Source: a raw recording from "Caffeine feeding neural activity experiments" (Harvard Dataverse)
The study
Five starved, tethered adult female Drosophila expressing GCaMP6f and tdTomato in all neurons were imaged in 4-min trials before, during and after drinking sucrose alone (one fly) or sucrose with 8 or 40 mg/ml caffeine (one and three flies). Trials of one fly are repeated measures.

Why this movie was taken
It is a post-feeding trial of the sucrose-only control, starting 9.7 min after its feeding trial (8 mg/ml sucrose) began; the fly is on an air-supported ball. Top left: two-photon cross-section of the cervical connective (axons between brain and nerve cord), dorsal up (inferred), 0.48 µm/px across; GCaMP green (calcium), tdTomato magenta (anatomy), not motion-corrected. The paired giant fibres lie at the dorsal midline. Top right: motion-corrected GCaMP dF/F, black 0 or less, blue 40%, red 100%, orange 200%, yellow 300%, white 400% or more; F0 comes from this trial's dim frames, and residual motion can mimic signal, mainly at edges. Bottom: synchronised side camera, head right, scale unknown. 243 frames, 0.986 s each, 0-239.5 s; each is a time average, so leg and ball motion blurs and steps are unresolved.

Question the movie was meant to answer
After a sucrose-only meal, does calcium in the connective change over the trial, where and when, and how does it relate to the fly's visible behaviour?

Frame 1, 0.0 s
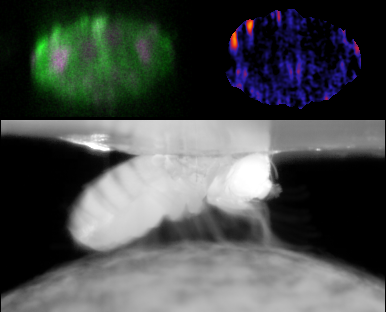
The cervical connective carries nearly all neural traffic between the fly's brain and nerve cord: descending axons bring commands for walking, grooming and escape, while ascending axons report leg and body state. Spikes open voltage-gated calcium channels, and GCaMP6f in every neuron turns the calcium rise into fluorescence that outlasts each spike, so this cross-section sums activity across many axons. tdTomato is insensitive to calcium and marks anatomy and movement. The trial asks whether a sugar meal, through gut and haemolymph signals or satiety, is followed by slow or regional calcium changes beyond those tied to behaviour. It is one fly without caffeine.

At this moment most of the connective is near its resting level, with scattered dF/F mostly below 40%. Two dorsolateral axon groups on one flank are the exception, reaching roughly 200%, with a weaker rise at the opposite edge and a narrow dorsal strand near 90%. The same dorsolateral strands are bright in raw GCaMP, but brightness alone does not prove activity, and residual motion could inflate edge values. Two GCaMP-poor patches beside the dorsal midline are probably the giant fibres, quiet here. The legs and ball surface are blurred, so the fly is walking and these axons may carry locomotor traffic. The proboscis is not extended. The abdomen is full, about 9% larger in side view at rest than in this fly's pre-feeding trial, consistent with swallowed fluid, though posture could contribute.

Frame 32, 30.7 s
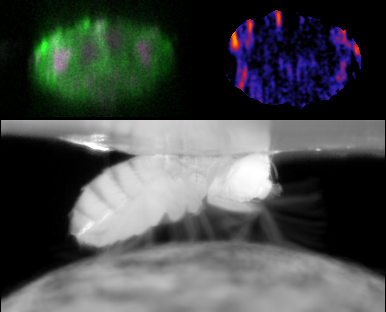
The connective's activity follows the fly's switches between walking and standing. While the legs and ball blur, the dorsolateral axon groups reach roughly 150-400% dF/F. From about 11 to 15 s the fly stands: the legs and ball are sharp, most axons fall silent within about two seconds, and the outermost dorsolateral groups fade last, reaching near zero by 13.9 s. At 15.8 s the legs and ball blur again while dF/F is still near zero, and one second later the same groups are active. Calcium therefore trails visible movement at this restart, perhaps because the movement began late in that average or GCaMP was still rising. The zero itself is partly built in, because F0 comes from dim frames, but the same groups recover, which favours a real state change over drift.

This strengthens the locomotor reading: these axons probably carry descending drive for leg movement, ascending reports of it, or both. In other flies, walking was the state most often encoded by both descending (PMC9605690) and ascending axons (PMC10076225), and one slice cannot separate them. A broad dorsal-midline patch also reaches roughly 60-80% at 1.0-2.0 s, during walking.

Now the opposite flank and a strand near the dorsal midline are stronger than at the start, while one dorsolateral group has weakened from its peak. The probable giant fibres remain quiet, and no slow meal-related rise is evident.

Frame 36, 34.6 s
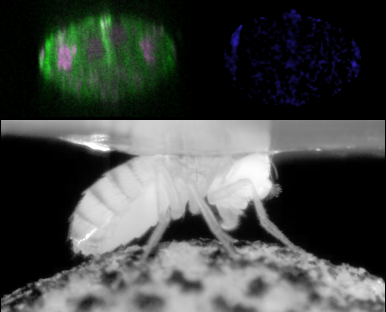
The fly moves from walking into quiet standing, and connective activity outlasts the walking. By 31.7 s the ball has nearly stopped, but the forelegs still sweep ahead of the head and the lateral axon groups stay strong. At 32.7 s, with the near legs planted and fainter foreleg sweeping left, ventrolateral activity has fallen while the outermost dorsolateral groups remain high. These fade after the legs become still at 33.6 s, to below about 40% by 34.6 s.

Ball rotation alone therefore cannot explain the signal; these axons probably also carry foreleg commands or sensory feedback. The final second of fading may include calcium clearance and indicator decay as well as lingering spikes.

A rounded lobe hangs below the head once the legs are planted, most likely the proboscis. Resting flies often extend it spontaneously (PMC10076225), and here it is out while the connective falls quiet.

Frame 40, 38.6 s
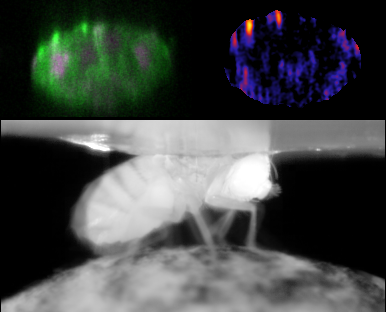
The fly leaves its quiet stance and walks again, and the axons in its connective become active within about a second. At 35.6 s the near legs are still planted and dF/F is near zero, although faint smears ahead of the head suggest movement was just beginning. By 36.6 s the legs and ball are blurred and two dorsal strands exceed 100%. One-second averages cannot show whether command precedes movement.

The axon groups then diverge. Lateral and ventrolateral groups strengthen as the ball blurs most at 37.6 s. The dorsal strands keep rising to about 200-300% at 38.6 s, when ball texture partly returns but the hindlegs and abdomen still move. They may carry abdominal or postural signals, or indicator lag may be delaying their peak. Raw GCaMP brightens in both strands, supporting real calcium despite tissue shifts. The probable giant fibres remain quiet.

The proboscis, lowered at 35.6 s, is no longer visible once the legs move, so the fly has probably withdrawn it for walking.

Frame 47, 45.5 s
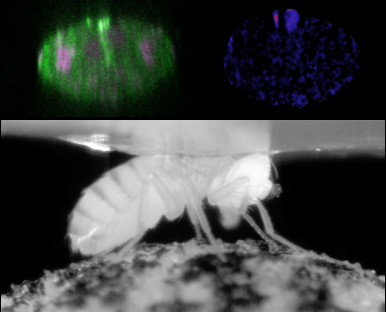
The fly walks in two short bouts separated by a brief stop, and its locomotor axons switch off within about a second of each halt. At 40.6 s the legs are planted and dF/F is near zero almost everywhere, so the dorsal strands' persistence through 39.6 s looks more like continuing drive or feedback than slow indicator decay. Walking resumes, and by 43.5 s, with the ball streaking, dorsolateral and ventrolateral groups rise again. At 44.5 s only the forelegs still sweep, and one dorsolateral strand stays high.

The second quiet stance differs. A broad dorsal-midline patch, already near 40% at 43.5 s while the fly walks, is still there at 45.5 s when most axons are quiet, and a narrow dorsal strand beside it approaches 100%. The patch therefore begins in the walk and outlasts it, which suggests slow calcium clearance or a lingering state signal. The probable giant fibres, deeper, stay quiet.

The proboscis is lowered at 45.5 s with both forelegs planted. Elsewhere, one ascending class ramps over trains of proboscis extensions (PMC10076225), but here the patch is up before the proboscis appears, so extension did not trigger it. Residual edge motion remains possible.

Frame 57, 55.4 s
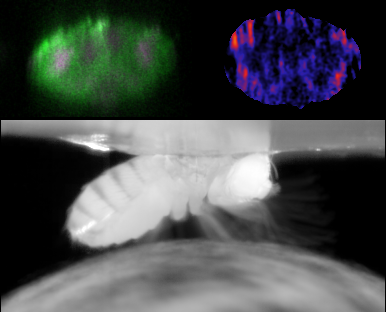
The fly leaves quiet stance for vigorous walking, and its axon groups follow different time courses. At 47.5 s the legs are still mostly planted and the connective is near zero; at 48.5 s the ball blurs and lateral axons rise. When the ball nearly halts at 50.5 s, with faint smears ahead of the head, the dorsolateral groups and the narrow dorsal strand reach roughly 200%. These axons therefore probably carry more than walking speed, perhaps foreleg movement or posture, though lag from the preceding walk could contribute.

Ventrolateral groups track the ball more closely: they rise on both flanks with the first walking seconds, dip by about half at the 50.5 s halt, return with renewed motion and exceed 100% by 55.4 s, consistent with leg drive or feedback. The tissue shifts, so exact edge values are uncertain.

The narrow dorsal strand is off at 47.5 s while the proboscis is still out, then peaks at 50.5 s without it, so it does not report extension. The dorsal-midline patch has faded to roughly 25% with the proboscis still lowered. The probable giant fibres stay quiet, and the low activity at 47.5 s argues against a steady post-meal rise so far.

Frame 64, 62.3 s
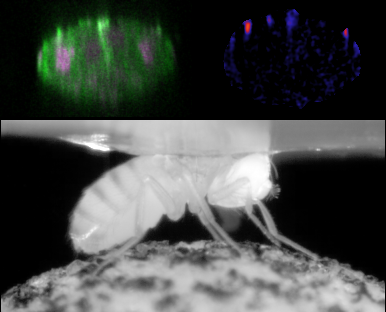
The fly ends a walking bout of several seconds, and its connective shuts down in stages. While the legs move through 60.4 s, the dorsolateral axons stay active, but the ventrolateral groups fluctuate: one flank peaks again at 58.4 s and both are weaker than at 55.4 s by 60.4 s. They therefore do not simply follow whether the fly walks; leg coordination or turning may matter. The narrow dorsal strand flickers, strong at 56.4, weak at 57.4 and strong again from 58.4 s, with the abdomen also shifting by 59.4 s, which fits an abdominal or postural signal.

At 61.4 s the near legs are planted, ventrolateral activity has collapsed, and only a faint foreleg smear remains. By 62.3 s a dorsolateral strand on each flank still exceeds 100%. Decaying GCaMP could contribute, or these axons may carry posture or residual drive.

The dorsal-midline patch is up at 57.4 s during walking and again from 60.4 to 62.3 s at roughly 40%. The proboscis appears only at 62.3 s, so the patch again precedes extension and outlasts the walk, as at 45.5 s. The probable giant fibres stay quiet, and no lasting meal-related rise appears.

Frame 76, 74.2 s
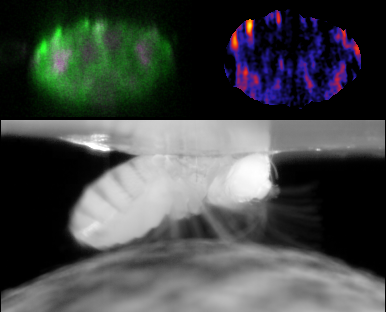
The fly rests for several seconds, extending and shortening its proboscis, then returns to vigorous walking. With the legs planted, the proboscis lengthens by 64.3 s, stays long at 66.3 s and shortens by 68.3 s, yet the connective is almost silent. The dorsal-midline patch fades over about four seconds as the proboscis lengthens, so it does not report sustained extension; slow decay after walking explains it better. One dorsolateral strand lingers weakly, so a slow postural signal or edge motion remains possible.

By 70.3 s the legs and ball are blurred. Ventrolateral groups and one dorsolateral strand already rise, while the outermost dorsolateral strands lag near zero on both flanks. By 72.2 s dorsolateral groups reach about 200-400% and ventrolateral groups exceed 100% on both flanks, persisting in part at 74.2 s. Drive or feedback probably builds as the bout continues, with indicator rise adding delay. The probable giant fibres stay quiet, and the near-zero rest again argues against a lasting post-meal rise.

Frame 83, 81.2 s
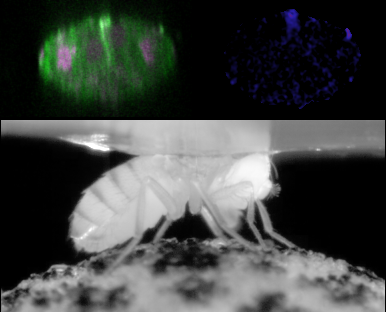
The fly slows, bursts into walking again, then stands, and its axon groups separate by how closely they follow leg movement. As the ball slows at 76.2 s, ventrolateral activity falls below about 40%, then partly recovers with vigorous walking at 77.2 s, consistent with leg drive or feedback. One dorsolateral strand stays above about 150% throughout and peaks near 400% at 78.2 s, so it probably reflects a sustained locomotor state or the continuing foreleg movement. The narrow dorsal strand, strong at 75.2 s, falls below 100% by 77.2 s although walking is vigorous, again not matching speed.

Once the legs are planted at 80.2 s, most axons fall near zero and the dorsolateral remnants fade by 81.2 s. The dorsal-midline patch, already about 40% at 79.2 s while the legs still move, remains at 80.2 s and is weakening at 81.2 s as the proboscis lengthens. It therefore starts before the stop and decays more slowly than the other axons, rather than marking stance or extension, though tissue shift at this edge could contribute. The probable giant fibres stay quiet, and the quiet baseline returns again.

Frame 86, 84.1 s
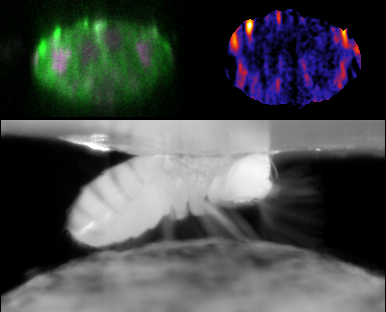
The fly goes from rest into vigorous walking, and one axon strand becomes active ahead of the rest. At 82.1 s, when the legs and ball only begin to blur, a dorsolateral strand on a single flank rises above 100% while nearly everything else stays near zero. The tissue has barely shifted and the raw GCaMP strand brightens, so this is probably real calcium, but movement has already begun within that average, so it cannot be called a preparatory command.

By 83.1 s the forelegs sweep ahead of the head and this strand reaches about 400%. The remaining dorsolateral and ventrolateral groups now rise together, each to roughly three-quarters or more of its usual walking level, and the ventrolateral groups touch 100% on both sides at 84.1 s. The single leading strand, on one flank only, could carry a turn or an asymmetric foreleg action; in other flies, turn-related descending axons lie on both sides but are enriched on the side of the turn (PMC9605690).

The dorsal-midline patch fades at 82.1 s while the proboscis is still out, again arguing against a signal of sustained extension. The probable giant fibres remain quiet.

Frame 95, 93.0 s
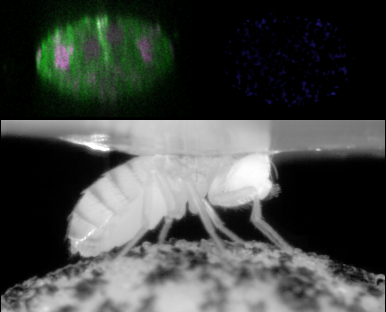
The fly shifts from walking to foreleg movement over a nearly stationary ball, probably grooming, leg rubbing or reaching, then stands still. Ventrolateral axons fall to low levels as the ball slows at 85.1 s and partly recover as it blurs from 86.1 s, strengthening their link to walking intensity through leg drive or feedback.

At 89.1-92.0 s the visible rear legs are mostly planted while the forelegs sweep ahead of the head. Ventral and ventrolateral groups drop below about 80% and the outermost dorsolateral groups fade, but one inner dorsolateral strand climbs from roughly 100% to 200%. This supports a foreleg-related contribution in that strand, separate from the walking-related traffic around it. In other flies, ascending cells that project only to the foreleg segment of the cord encode foreleg-dependent actions (PMC10076225).

By 93.0 s the foreleg is planted and dF/F is near zero throughout, so no lasting meal-related rise appears. No proboscis and no dorsal-midline patch are visible. The probable giant fibres stay quiet.

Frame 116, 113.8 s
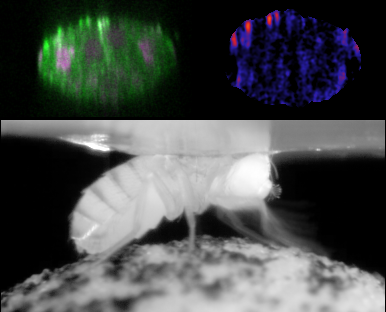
The fly mostly stands, with proboscis movements at rest, one brief stepping movement near 104 s and a short walk at 111.8-112.8 s. At 97.0 and 110.8 s the proboscis is down with a smear beneath it, consistent with movement inside the one-second average, yet dF/F is near zero apart from one flank's edge strand, which may reflect posture or residual motion.

The forelegs sweep at 98.0-100.0 and 106.9 s with only weak, scattered activity, so sweeping alone is not sufficient for the strong dorsolateral signal seen at 90-92 s. A faint dorsal rise at 100.0 s lies with the narrow dorsal strand, not in the midline patch. At 103.9-105.9 s all visible legs blur and the ball moves. The narrow dorsal strand exceeds 100%, followed by a dorsolateral strand near 80%, while ventrolateral groups stay below about 40%: a small step recruits dorsal traffic first.

The walk at 111.8-112.8 s, with the ball fully blurred, brings dorsolateral and ventrolateral groups up together. As the ball slows at 113.8 s, dorsal and dorsolateral strands on one flank remain at roughly 100-150% and the ventrolateral groups fall. The probable giant fibres stay quiet, and no sustained post-meal rise appears.

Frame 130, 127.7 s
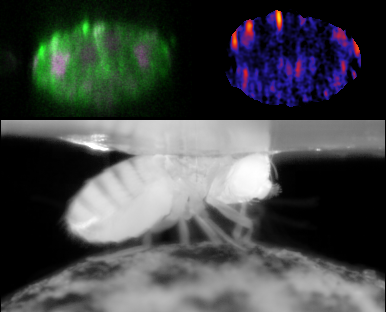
The fly moves through a short walk, a pause and vigorous walking, and probably excretes a drop of fluid while ventrolateral traffic is at its strongest so far. The legs and ball start to blur at 115.8 s with dF/F still low. Walking at 116.8-117.8 s drives a dorsolateral strand to almost 400% and the narrow dorsal strand near 190%; at 118.8 s, with the near legs planted, both remain at roughly 150-200%, fitting calcium left from that walk. By 120.7 s the connective is almost silent while the proboscis moves.

Walking resumes at 121.7 s. At 123.7 s a round, translucent drop is seen at the tip of the abdomen in a single frame, gone in the next, so the fly has probably voided fluid. From 123.7 to 126.7 s the ventrolateral groups on both flanks hold around 100%, their highest sustained level yet. Broad leg drive or feedback explains this most simply, since the rise began with walking, but abdominal traffic could add to it.

At 127.7 s the ball slows, the forelegs draw together below the head and the abdomen lifts. The narrow dorsal strand reaches about 270% with brighter raw GCaMP, compatible with an abdominal or postural signal despite tissue shift. The probable giant fibres stay quiet, and the 120.7 s baseline again opposes a sustained post-meal rise.

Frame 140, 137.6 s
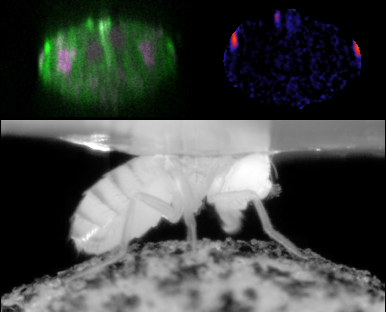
The fly walks for several more seconds, then stands, and its axon groups differ in what they follow. As the ball slows at 132.6 s, ventrolateral activity falls, then partly recovers with renewed walking at 134.6-135.6 s, again fitting leg drive or feedback. The inner dorsolateral strand on one flank peaks near 300% at 129.6-130.6 s and weakens while walking continues, so it does not simply report speed.

The narrow dorsal strand drops once walking resumes and is weak, near 50%, at 132.6 s while the abdomen visibly swings. It reaches only about 100% when the abdomen bends down at 135.6 s, weakening the abdominal role considered at 127.7 s.

By 137.6 s the legs are planted and most axons are near zero, but the outermost dorsolateral strands remain near 150% on both flanks, as they did just after earlier stops, probably through slow decay or lingering posture signals. A faint dorsal-midline patch is present with the proboscis lowered, but it was stronger, at roughly 30-50%, through the slow walking of 128.7-134.6 s, so neither stance nor extension is needed for it. The probable giant fibres stay quiet.

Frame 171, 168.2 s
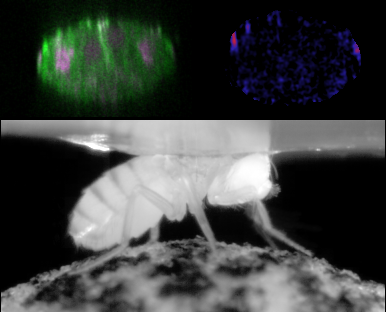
The fly alternates between walking, standing and foreleg movement, and its calcium runs slightly behind its legs. Foreleg sweeping with ball motion at 142.5 s comes with dorsolateral activity near 200% and ventrolateral strands around 100%. The outermost dorsolateral strands outlast the stop near 145 s by about two seconds, and at 147.5 s the legs are planted and the section is near zero. The proboscis is out then without a dorsal-midline patch.

Fast walking at 152.4 s restores the dorsolateral axons and drives the narrow dorsal strand to about 200%. The fly stands again near 155-157 s in near silence. At 158.3 s the legs and ball blur clearly while dF/F is still near zero; by 159.3 s the axons are active. As at 15.8 s, this is the first second of a movement, caught before GCaMP builds. The reverse occurs at 163.3 s, just after a walk: the ball is almost still, yet one outer dorsolateral strand is near 200% as the forelegs sweep, perhaps carrying foreleg signals but more simply calcium left from stepping. The dorsal-midline patch is near 30-35% at that stop and gone two seconds later.

A brief walk follows, and by 168.2 s most axons are quiet, the probable giant fibres included. No lasting post-meal rise appears.

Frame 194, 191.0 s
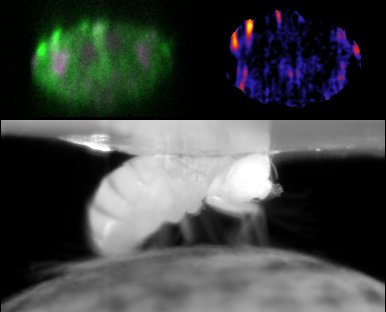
The fly walks, rests and walks again, and the two bouts recruit different axons. At 172.2 and 176.2 s the legs and ball blur strongly, yet ventrolateral activity stays mostly below 100%, while the inner dorsolateral strand on one flank climbs to about 200-300%. At 187.0 and 191.0 s, with similar blur, ventrolateral groups on both flanks and small ventromedial strands reach roughly 100%. Ventrolateral traffic therefore does not follow walking alone; turning, leg loading or coordination may set it, but one-second averages hide the steps.

The abdomen curls sharply down and forward by 191.0 s, yet the narrow dorsal strand weakens from about 200% at 187.0 s, further against a simple report of abdominal bending. The inner dorsolateral strand peaks instead, but it was also high with the abdomen extended at 176.2 s.

Between bouts, at 183.1 s, the connective is almost silent apart from a small spot at one edge, while a smear below the head suggests proboscis movement. Nearly 13 min after feeding began, this again argues against a sustained rise. The probable giant fibres stay quiet.

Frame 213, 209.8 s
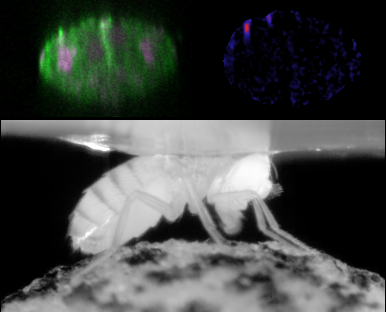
The fly keeps walking vigorously, then slows and stands, and its locomotor axons fall quiet with it. Through 203.9 s the legs and ball blur in every sampled frame, and the outer dorsolateral strand on one flank stays near 200%, fitting a sustained locomotor state. Ventrolateral groups dip at 196.9 s and recover to roughly 100% by 203.9 s despite continued walking, so leg coordination or turning may modulate them.

The abdomen is curled at both 196.9 and 199.9 s, yet the narrow dorsal strand is nearly silent in the first and near 200% in the second, so abdominal posture alone does not set it. As walking eases at 206.8 s, ventrolateral activity falls while the inner dorsolateral strand peaks near 200-300%. The dorsal signal now lies slightly more lateral, either a neighbouring axon group or shifted tissue.

By 209.8 s, with the legs planted and the probable proboscis lowered, only the inner dorsolateral strand remains near 100%, perhaps residual drive, posture or decay. The probable giant fibres stay quiet, and the return to baseline about 13 min after feeding began again opposes a sustained rise.

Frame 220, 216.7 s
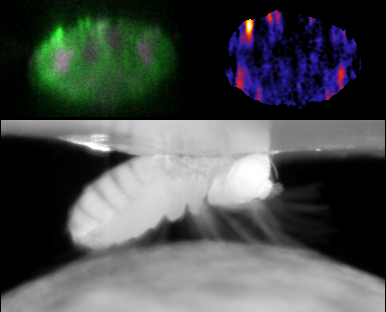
The fly goes from standing into vigorous walking, and its locomotor axons rebuild from near silence. At 210.8 s the near legs hold the same stance, yet the inner dorsolateral strand left at 209.8 s has faded, favouring calcium decay or ending drive over the posture signal I considered. Faint smears ahead of the head suggest a foreleg is already moving, probably too briefly to raise GCaMP.

At 211.8 s, with legs and ball blurred, this strand exceeds 200%. Ventrolateral groups on both flanks rise in the same second, to about four-fifths of their usual walking level, while the outermost dorsolateral strands reach only about half of theirs. The dorsolateral and ventrolateral groups are thus recruited together here rather than in sequence. As ball texture partly returns at 215.7 s, dorsal and ventrolateral activity dips, then recovers with stronger blur at 216.7 s, when the inner strand nears 400%. In this bout, therefore, even the dorsal strands follow walking intensity, although tissue shift makes the final edge values uncertain.

The proboscis is no longer visible once walking is established, so it has probably retracted. The probable giant fibres stay quiet.

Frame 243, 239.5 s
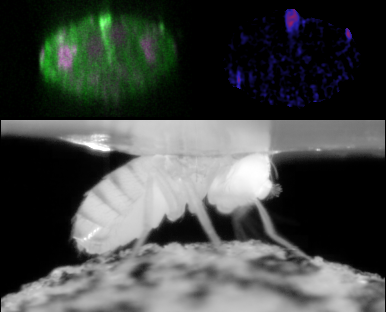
The fly walks, stands, walks again and stops, and its connective follows each switch, though the two walking bouts engage different axons. As the earlier bout wanes by 220.7 s, ventrolateral activity weakens despite continued leg blur. By 227.6 s the legs are planted, the proboscis is out and dF/F is near zero. When stepping resumes, the opposite flank's dorsolateral strand reaches about 250% and small central strands about 70%, at 231.6 and 235.5 s alike despite different ball blur. This may reflect turning, which modulates descending axons more than speed does in other flies (PMC9605690), or foreleg action, but distorted edges make the peak uncertain.

The dorsal-midline patch rises at 237.5-238.5 s to nearly 100% with brighter raw GCaMP, while the fly is still walking. At 239.5 s the legs are planted again, with smears below and ahead of the head, and the patch persists at roughly 60% while most other axons are quiet. It therefore starts before the stop and outlasts it, which fits a slow signal raised during movement rather than one marking stance or proboscis extension.

The probable giant fibres stay quiet. Repeated returns to baseline, nearly 14 min after feeding began, support behaviour-linked traffic in this fly over a sustained rise during the trial. Raw GCaMP in quiet frames also stays within a few percent from the first minute to the last, so no slow drift hides beneath F0, although an offset already present when the trial began would.

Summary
The cervical connective carries descending commands and ascending body reports. In this fly its calcium mainly follows behavioural state: walking bouts raise it and quiet standing returns most axons to near baseline, usually within a second or two (10.9-13.9, 33.6-34.6, 80.2-81.2, 145.5-147.5 s). At some restarts the first second of leg movement precedes the calcium (15.8, 158.3 s). Total tdTomato barely differs between walking and standing while total GCaMP rises by about a fifth, so movement artefact alone does not explain this.

The axon groups differ. Inner dorsolateral axons often reach 200-400% dF/F in walking (78.2, 84.1 s), and one strand also rises during foreleg movement over a nearly still ball (89.1-92.0 s). Ventrolateral axons track ball motion most closely but also vary within sustained walking (172.2-191.0 s), so coordination or turning may matter. The outermost dorsolateral axons rise later and outlast stops (33.6, 137.6 s). A narrow dorsal strand comes on with walking but flickers without matching speed or abdominal posture. A dorsal-midline patch rises during some walks and decays slowly after them. The probable giant fibres stay quiet. One slice cannot separate descending from ascending traffic.

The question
The movie answers this partly. Calcium changes repeatedly, mostly in lateral and dorsal axon groups and mostly with walking or foreleg movement (55.4 and 84.1 s, against quiet stance at 147.5 s). I see no progressive rise: near-zero frames recur from 13.9 to 227.6 s, about 10 to 13.5 min after feeding began, and raw GCaMP in quiet frames stays within a few percent. The same fly before feeding shows the same coupling of activity to ball motion (correlation 0.83 before, 0.70 here). By contrast, one high-caffeine fly was coupled before feeding (0.79), but 28 min after its feeding trial began it showed strong activity on a still ball, with the coupling gone (-0.08). The measure can therefore detect activity unlinked to walking, and this sucrose trial shows little.

The movie cannot show whether sucrose caused anything. The flies differ in dose and time, each trial's own F0 hides a constant offset, and there is one sucrose fly. Edge motion, indicator decay and one-second averages limit amplitude and order.

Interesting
1. The dorsal-midline patch begins while the fly still moves (43.5, 79.2, 237.5 s) and lasts one to four seconds into the stop (45.5, 62.3-65.3, 239.5 s), including before the proboscis appears. It also occurs before the meal, at up to about 75%. It could be slow calcium in axons active late in walking. Confidence is moderate for the timing, low for the cause. Faster imaging with sparse driver lines would test it.

2. The fly probably excretes a drop at 123.7 s, as ventrolateral groups on both flanks reach their highest sustained level of the trial (123.7-126.7 s). The abdomen was about 9% larger in side view than before feeding and looks slightly smaller afterwards, though posture could contribute. Confidence is moderate for the drop and low for any neural link. Dyed food and rear-view video would test it.

3. Dorsolateral and ventrolateral groups usually rise together at walking onsets, with the outermost dorsolateral strands lagging (70.3, 211.8 s); one strand leads at 82.1 s. This could be different traffic or different calcium clearance. Confidence is moderate for the order. Separate imaging of ascending and descending axons with leg tracking would test it.

4. The fly repeatedly lowers its proboscis at rest while most of the connective is silent (64.3-66.3, 147.5 s). Proboscis motor neurons have their dendrites in the brain's subesophageal zone (PMC7316511), so extension may need little neck traffic. Resting flies extend spontaneously (PMC10076225), and this one does so before the meal, so the meal is not required. Confidence is high for the behaviour, moderate for the reading.

